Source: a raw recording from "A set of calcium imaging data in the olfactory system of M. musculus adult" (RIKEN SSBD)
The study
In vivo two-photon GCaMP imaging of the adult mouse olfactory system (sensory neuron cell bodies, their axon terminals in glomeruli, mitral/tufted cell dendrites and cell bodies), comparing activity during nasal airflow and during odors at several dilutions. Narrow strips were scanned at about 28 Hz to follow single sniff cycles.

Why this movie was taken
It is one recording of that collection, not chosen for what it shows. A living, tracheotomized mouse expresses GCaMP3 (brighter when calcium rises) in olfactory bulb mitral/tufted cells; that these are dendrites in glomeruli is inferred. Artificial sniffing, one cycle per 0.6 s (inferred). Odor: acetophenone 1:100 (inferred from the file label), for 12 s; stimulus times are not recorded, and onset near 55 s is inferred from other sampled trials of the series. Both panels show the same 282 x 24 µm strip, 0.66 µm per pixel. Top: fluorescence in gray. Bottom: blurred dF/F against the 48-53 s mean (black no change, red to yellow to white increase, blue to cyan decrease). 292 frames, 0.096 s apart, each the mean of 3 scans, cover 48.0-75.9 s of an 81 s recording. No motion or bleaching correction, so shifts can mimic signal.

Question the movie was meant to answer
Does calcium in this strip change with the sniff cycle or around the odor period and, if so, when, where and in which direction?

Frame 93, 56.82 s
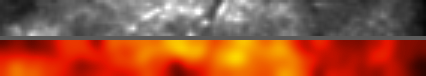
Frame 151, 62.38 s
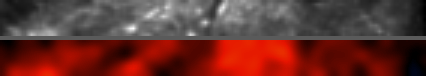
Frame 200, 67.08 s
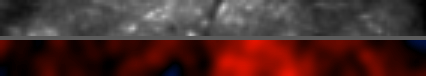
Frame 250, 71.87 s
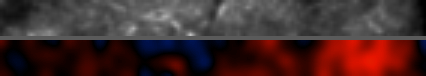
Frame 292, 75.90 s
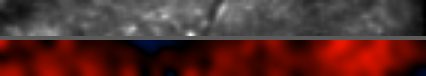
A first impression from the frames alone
A region weakly excited during odor becomes the most active tissue when odor drive ends, and its rise starts before the neighbouring band has lost its drive. Seen: this neuropil is only about 8% above average at 67.08 s, is as bright as or brighter than the band by 67.85 s, reaches about 30% by 68.04 s, and stays high to 75.90 s. The band still crests at about 46% at 67.46 s and about 30% at 68.04 s, so the rise overlaps the band's last strong cycles. Notes record the same rise in three repeat trials. Established: some neurons around glomeruli fire at odor offset. Inference: simple release from inhibition driven by the band should start after the band falls. The overlap favours a trigger from odor leaving this glomerulus's own receptors, relief of local feed-forward inhibition, or rebound with persistent dendritic depolarization. A repeatable depth change is not excluded, because tissue texture changes over the same seconds.

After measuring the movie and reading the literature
A patch lights up when the smell ends
In a mouse's smell centre, one glomerulus-sized patch whose odor response had faded became the brightest tissue in view as a 12-second odor ended, in four of four recordings of one spot; the brightening was abrupt in three, and a slight shift of tissue depth is not fully excluded.

No blank trial, second odor duration or structural label was available, so neither dependence on odor offset nor mechanism could be tested. The sample is four trials of one field.

The field holds a strongly odor-driven band about 55 um wide and, beyond an abrupt edge, a dimmer patch about 70 um wide, probably two neighbouring glomeruli (inference). Each inhalation drives the band throughout the odor. The patch first peaks at 33-37% and settles to 9-13%.

Around odor end, left, middle and band tissue dims in four of four trials and the patch brightens, to 18-27% within two seconds and 19-29% by 17-19.5 s. It holds the brightest column in every trial and later window, and the less processed gray panel agrees. The step exceeds all earlier fluctuations in three of four trials; in FOV2_16 it does not. Nor is it a plain plateau: the patch dips, then rises again, by more than the first step in two of four. The gain map repeats (r 0.88-0.98) but does not match the patch's odor-onset map. Sniff-locked amplitude falls in three trials and grows in one although the mean rises in all, so most of the added signal is tonic.

The first reader argued that the rise precedes the band's loss of drive, which would speak against simple release from inhibition. The visible order is indeed far first: four of four by threshold, three of four by ramp midpoint, and by 0.2-0.6 s in leave-one-out averages. But lost drive in the band can show only when the next crest fails, and calcium decays slowly. The averages place both within about one sniff. The order of drive is unresolved and release is not excluded.

Depth change is the serious artefact. Texture drifts everywhere from about 60 to 70 s, and left/middle texture also shifts more than usual across offset in all four trials. Far texture tracks far brightness afterwards, which activity alone could also produce. Against it, left/middle texture does not track the patch, other regions return to 0.98-1.12 of baseline brightness against 1.30-1.51 in the patch, and in-plane shifts are at most 0.4 um. Frame averaging and blur smear edges and times slightly but cannot reverse sign between neighbours.

The best reading, at 0.65, is an odor-offset calcium rise in a neighbouring glomerulus. OFF and rebound responses are known in juxtaglomerular cells and decrement responses in M/T spikes. What may be new is a sustained, glomerulus-sized M/T case, but the source paper and the main afterimage paper could not be read. Blank trials, varied odor duration and a structural dye would decide it.

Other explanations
1. Repeatable depth change. For: texture drifts in all regions from about 60 to 70 s; a filament appears near column 60; left/middle similarity drops across offset in 4 of 4; far texture tracks far brightness after offset (r 0.36-0.92), though activity would do that too. Against: left/middle texture does not track the far signal after 68.5 s (r 0.18, -0.27, 0.06, -0.02); late gray brightness is 0.98-1.12 of baseline elsewhere, 1.30-1.51 in far; texture similarity WITHIN the far patch across offset (0.935-0.960) is only slightly below or within its usual 0.943-0.980. Likelihood as main cause 0.2; it may inflate the late level.

2. Release from inhibition driven by the band. For: adjacency, nearly the same sniff. Against: the visible rise tends to come first, which calcium decay can explain; the patch is not below baseline during odor, though scattered light could hide suppression. Share among mechanisms 0.35.

3. Offset in the patch's own receptor input, or relief of its own feed-forward inhibition. For: timing at the first weakened sniff. Against: sniff coupling grows in only 1 of 4; no terminal recording. Share 0.3.

4. Slow spontaneous, centrifugal or onset-timed delayed change. For: later rises of similar size in 4 of 4; one duration only; the offset step is not distinct in FOV2_16. Against: timing and place repeat. Likelihood 0.12 as cause unrelated to odor end.

5. Bleaching, baseline drift or spill from the band. Opposite sign to the band and left tissue. Likelihood 0.03.

6. Sniff-rate change at offset (as in awake mice, PMC3610170). Cycling fixed at 1.665 Hz in the three fits legible in a check. Likelihood 0.01.

7. Projection, averaging or blur. Each frame is a mean of 3 scans and dF/F is blurred by 4 um; that smears times by about 0.1 s and edges by a few um, but cannot make a 70 um zone move opposite to its neighbour; the gray panel shows the same. Scattered light from the band would lower, not raise, the patch. Likelihood below 0.01.

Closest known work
Nearest opened: PMC3578271 (keyword passages). Same: in vivo two-photon calcium in mouse glomerular layer; OFF cells whose latency follows odor duration; odor-inhibited cells, 4 of 7 with rebound spiking. Differs: juxtaglomerular cell bodies, 2 s odor; the OFF responses shown are transient and cellular. Left as new: a glomerulus-sized M/T-dendrite patch staying raised at least 8 s after a 12 s odor, in one field.
- PMC6397952 (opened, passages). Same: a subset of M/T cells respond to concentration decrements on a single-sniff scale. Differs: spikes, no glomerular map.
- PMC8059884 (opened, passages). Same: glutamate input to M/T dendrites varies by glomerulus and odor, with slow return after offset. Differs: continuing odor responses, not a new rise.
- PMC8127944 (opened, passages). States that inhibition can induce rebound in tufted cells and extends its window 1 s past the plume; no such map in the passages read.
- PMC3610170 (opened, passages). Apparent M/T offset responses from sniff bursts in awake mice; here sniffing is fixed.
- PMC4219419 (opened, passages): fast on/off tufted cells; no matching offset rise in the passages read.
- PMC3761593 (odor afterimage; a check, not in the open collection): most relevant unread paper.

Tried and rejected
- Lead of far rise over band fall as evidence about mechanism: ramp fits, aligned averages, sniff-template residual, leave-one-out half-times. The visible order usually favours far first, but calcium decay and sniff gating prevent a statement about drive.
- Abrupt step in every trial: rejected; 3 of 4.
- Step unique to odor offset: rejected; comparable rises follow.
- Sniff-locking never larger after offset: rejected; larger in FOV2_18.
- Texture change only slow: rejected; left/middle similarity drops across offset in 4 of 4.
- In-plane motion: rejected. Depth change as main cause: less likely, not excluded.
- Same pattern at onset and offset: not supported (r -0.24 to 0.11).
- Source paper: not found. No control conditions were offered.

